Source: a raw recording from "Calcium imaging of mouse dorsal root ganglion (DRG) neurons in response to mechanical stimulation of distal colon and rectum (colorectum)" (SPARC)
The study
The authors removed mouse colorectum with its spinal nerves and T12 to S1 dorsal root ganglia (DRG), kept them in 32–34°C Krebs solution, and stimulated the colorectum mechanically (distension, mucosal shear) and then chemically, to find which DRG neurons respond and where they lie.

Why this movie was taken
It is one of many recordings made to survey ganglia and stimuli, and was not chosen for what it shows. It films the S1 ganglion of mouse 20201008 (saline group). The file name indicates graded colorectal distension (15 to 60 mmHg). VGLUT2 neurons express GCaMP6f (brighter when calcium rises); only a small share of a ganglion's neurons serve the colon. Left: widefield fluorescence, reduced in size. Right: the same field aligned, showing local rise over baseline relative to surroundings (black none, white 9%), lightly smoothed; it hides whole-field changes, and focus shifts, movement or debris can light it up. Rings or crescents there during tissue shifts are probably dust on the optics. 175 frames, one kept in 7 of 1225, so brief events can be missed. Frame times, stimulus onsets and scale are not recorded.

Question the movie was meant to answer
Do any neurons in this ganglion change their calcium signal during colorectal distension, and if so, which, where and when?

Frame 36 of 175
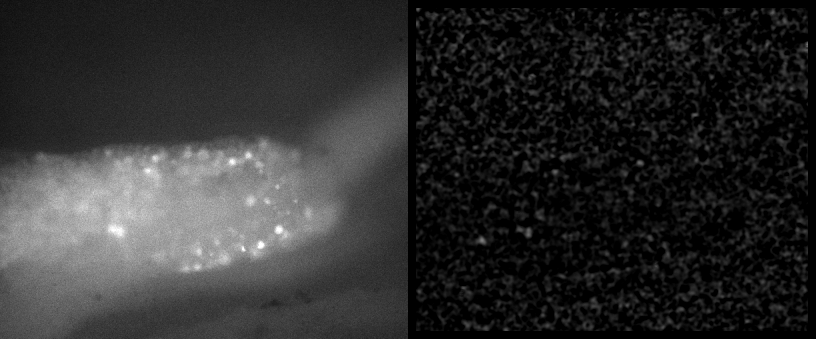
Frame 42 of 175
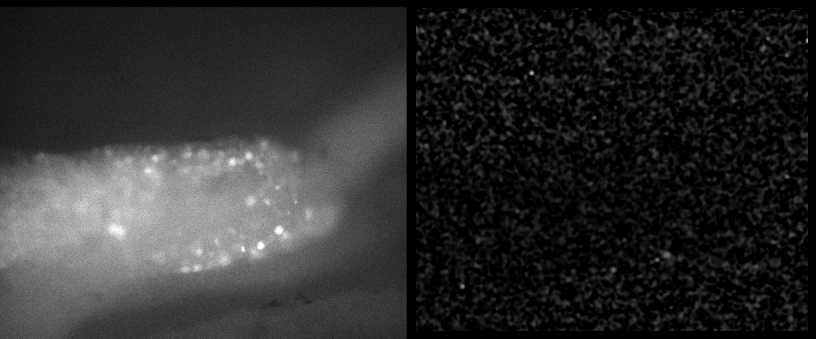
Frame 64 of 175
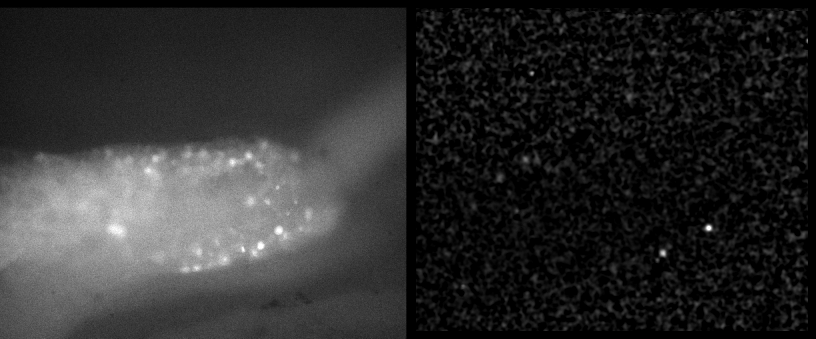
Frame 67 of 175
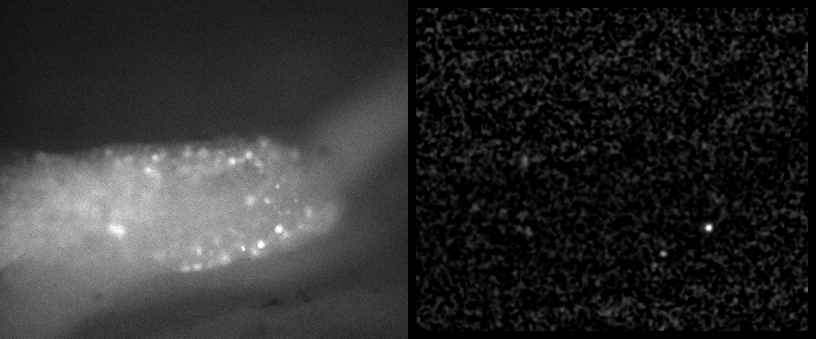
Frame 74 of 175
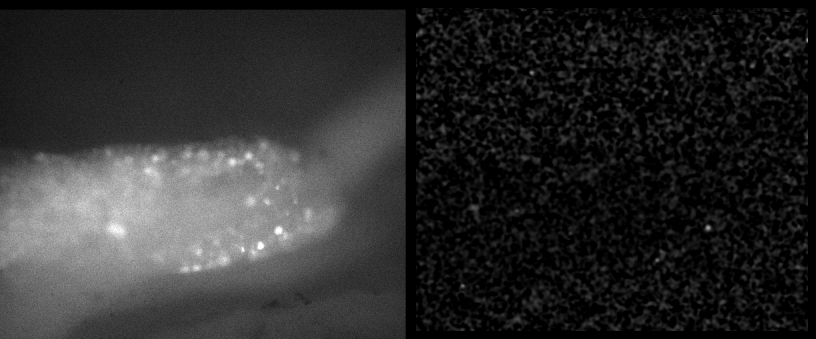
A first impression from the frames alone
A neuron recruited late into the second hold, long after the tissue stopped moving. Frames: this soma is silent throughout the first displaced period. It stirs at 54-56, climbs from 57 and nears the top of the map's range by 60, about 16 kept frames after the second shift, while background marks hold still. The active pair starts within about three kept frames of each shift. Knowledge: simple threshold crossing in a high-threshold stretch afferent should begin near the pressure step. Inference: slow recruitment through muscle contraction, tissue creep, released mediators such as ATP, or spike summation in the soma would give such a delay. One delayed onset could also be a coincidental spontaneous bout.

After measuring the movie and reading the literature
Gut-linked nerve cell lights up seconds late
When the colorectum was inflated to the second of four levels, one nerve cell in a mouse ganglion stayed quiet for more than half of the hold and then brightened by about 12%, but it did this in only one of four holds, so slow recruitment and chance firing cannot be told apart.

The tests that matter most did not support a fixed slow response. The neuron's link to the holds is not significant (p=0.21, against 0.02 for a clearly driven cell), it waits in only one of four holds, and it could not be re-tested in the sister run. Pressure and drug tests were not possible.

Sensory neurons of the colorectum are usually sorted by the pressure that makes them fire. The first reader noticed a neuron that seemed to wait within a hold before responding, and the pixels bear this out. Alignment borders reveal four tissue shifts of rising size, fitting four pressure steps (matching them to 15, 30, 45 and 60 mmHg is inference). The neuron is flat through hold 1 and about 13 kept frames of hold 2, stirs at 54, climbs from 57 and peaks at 13.7% at frame 60. The active cell on the same flank starts within 0-1 kept frames in all four holds. Movement, focus and background are steady, dust shows no further step, and none of 150 random sites behaves this way. If holds last 5 s, as in the paper, the wait is about 3 s. The left panel was measured directly, so the smoothed map did not create it; keeping one frame in seven could hide brief earlier events.

The cell stays raised through the next release and hold 3, without a rise at that step. It falls to near baseline, is raised again in hold 4, then stays at zero.

The sister recording of the same ganglion is mixed. The cell is not visible there. Two other neurons reach half-rise 16 frames into hold 2, and with this neuron and a fourth, 4 of 5 late in-hold rises fall at 16-17 frames. That hints at a delayed driver, but it was noticed afterwards, two of the four begin earlier and climb slowly, and matched cells change timing between runs. Two further neurons climb after the last release, with no stimulus.

I favour a high-threshold afferent with erratic recruitment (about 45%). A coincidental bout and a delay through contraction, creep or mediators are each about 25%. The source bath lists no nifedipine, so contraction is not ruled out. Cause and mechanism are untested.

The nearest paper, the source, defines the high-threshold class but gives no latency in the text read; its trace figures could not be seen. Bladder fibres that fire sporadically before a sharp rise are a parallel. What remains new is one cell's wait in one hold. Repeated runs in one focal plane with a pressure trace would decide.

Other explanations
1. Coincidental spontaneous or non-colonic bout (about 25%). For: p=0.21 for hold linkage; the signal outlasts the release; 2 Lyr1 cells climb after the last release with no stimulus (half-rise 161 and 167); holds cover 58% of frames. Against: silent in 1-53 and 140-175, raised again in hold 4.
2. A true delayed driver: muscle contraction, wall creep or mediators such as ATP (about 25%, untested). For: by half-rise, 4 of the 5 late in-hold events in the cells traced individually fall at +16 or +17 (main LATE hold 2 +17, L125 hold 4 +17; Lyr1 R132 and P147 hold 2 +16), the fifth being R132 at +24. This clustering was noticed after the fact and half-rise hides earlier gradual starts in two of them. The source bath lists no nifedipine, the group's 2019 bath has it. Against: ganglion displacement is flat at 53-57; LATE lacks the delay in holds 3 and 4; R132 and L125 change latency between runs. Ganglion shift is only a proxy for colon strain.
3. Summation of steady weak firing alone (about 3%). Against: single-spike transients last ~1.3 s, yet the trace is flat ~13 frames and then climbs in ~5.
4. Motion, focus, dust or an unseen pressure step (about 2%). Many other sites do change at step edges, as focus changes would make them, but LATE rises mid-hold with tissue still. A pressure change that does not move the ganglion cannot be excluded.

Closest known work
Nearest: PMC7991386, opened: same preparation, indicator, steps and high-threshold class; no latency or recruitment within a hold in the text read. What is left as new is only one cell's ~3 s wait in one hold.
PMC6513768, opened in part: same group, L5-S1 ganglia incl. S1, 5-s steps; few spikes at threshold, calcium summation; muscle-blocking bath; no latency result in the passages read.
PMC13254814, opened by passages (preprint): bladder fibres, some firing sporadically before a sharp rise in rate, and a class near silent until noxious pressure; during filling, another organ, electrical recording.
PMC3791392, opened by passages: stretch-evoked calcium transients in mouse colon afferent endings with nifedipine, so contraction is not needed; no delayed onset in the passages read.
PMC11017743, abstract only: spontaneous calcium transients in L4 ganglion neurons in inflammatory pain; bears on the chance rival.

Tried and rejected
Residual movement, focus, background and random-site false alarms as the cause: rejected. A further tissue step near 53-57: none seen. Data preparation: measurements used the left panel, not the smoothed map, with my own alignment; no averaging over time was applied to the main trace, so preparation did not make the delay. Keeping 1 frame in 7 can hide brief earlier events and limits onset to about one kept frame. Lyr1 as a simultaneous plane of the same trial: unlikely, since the field is shifted 61 px, shift sizes differ and matched cells behave differently. Run order unknown. A check misread the stacked panels and is discarded; a check redid it, but hold timing could not be read. UL84 may be partly focus and is not used. P147 in the main movie sits by bright neighbours and is not evidence of silence. The automatic survey also picks up edge sites and step-locked focus changes, so its total of rising sites is not a count of responding neurons.

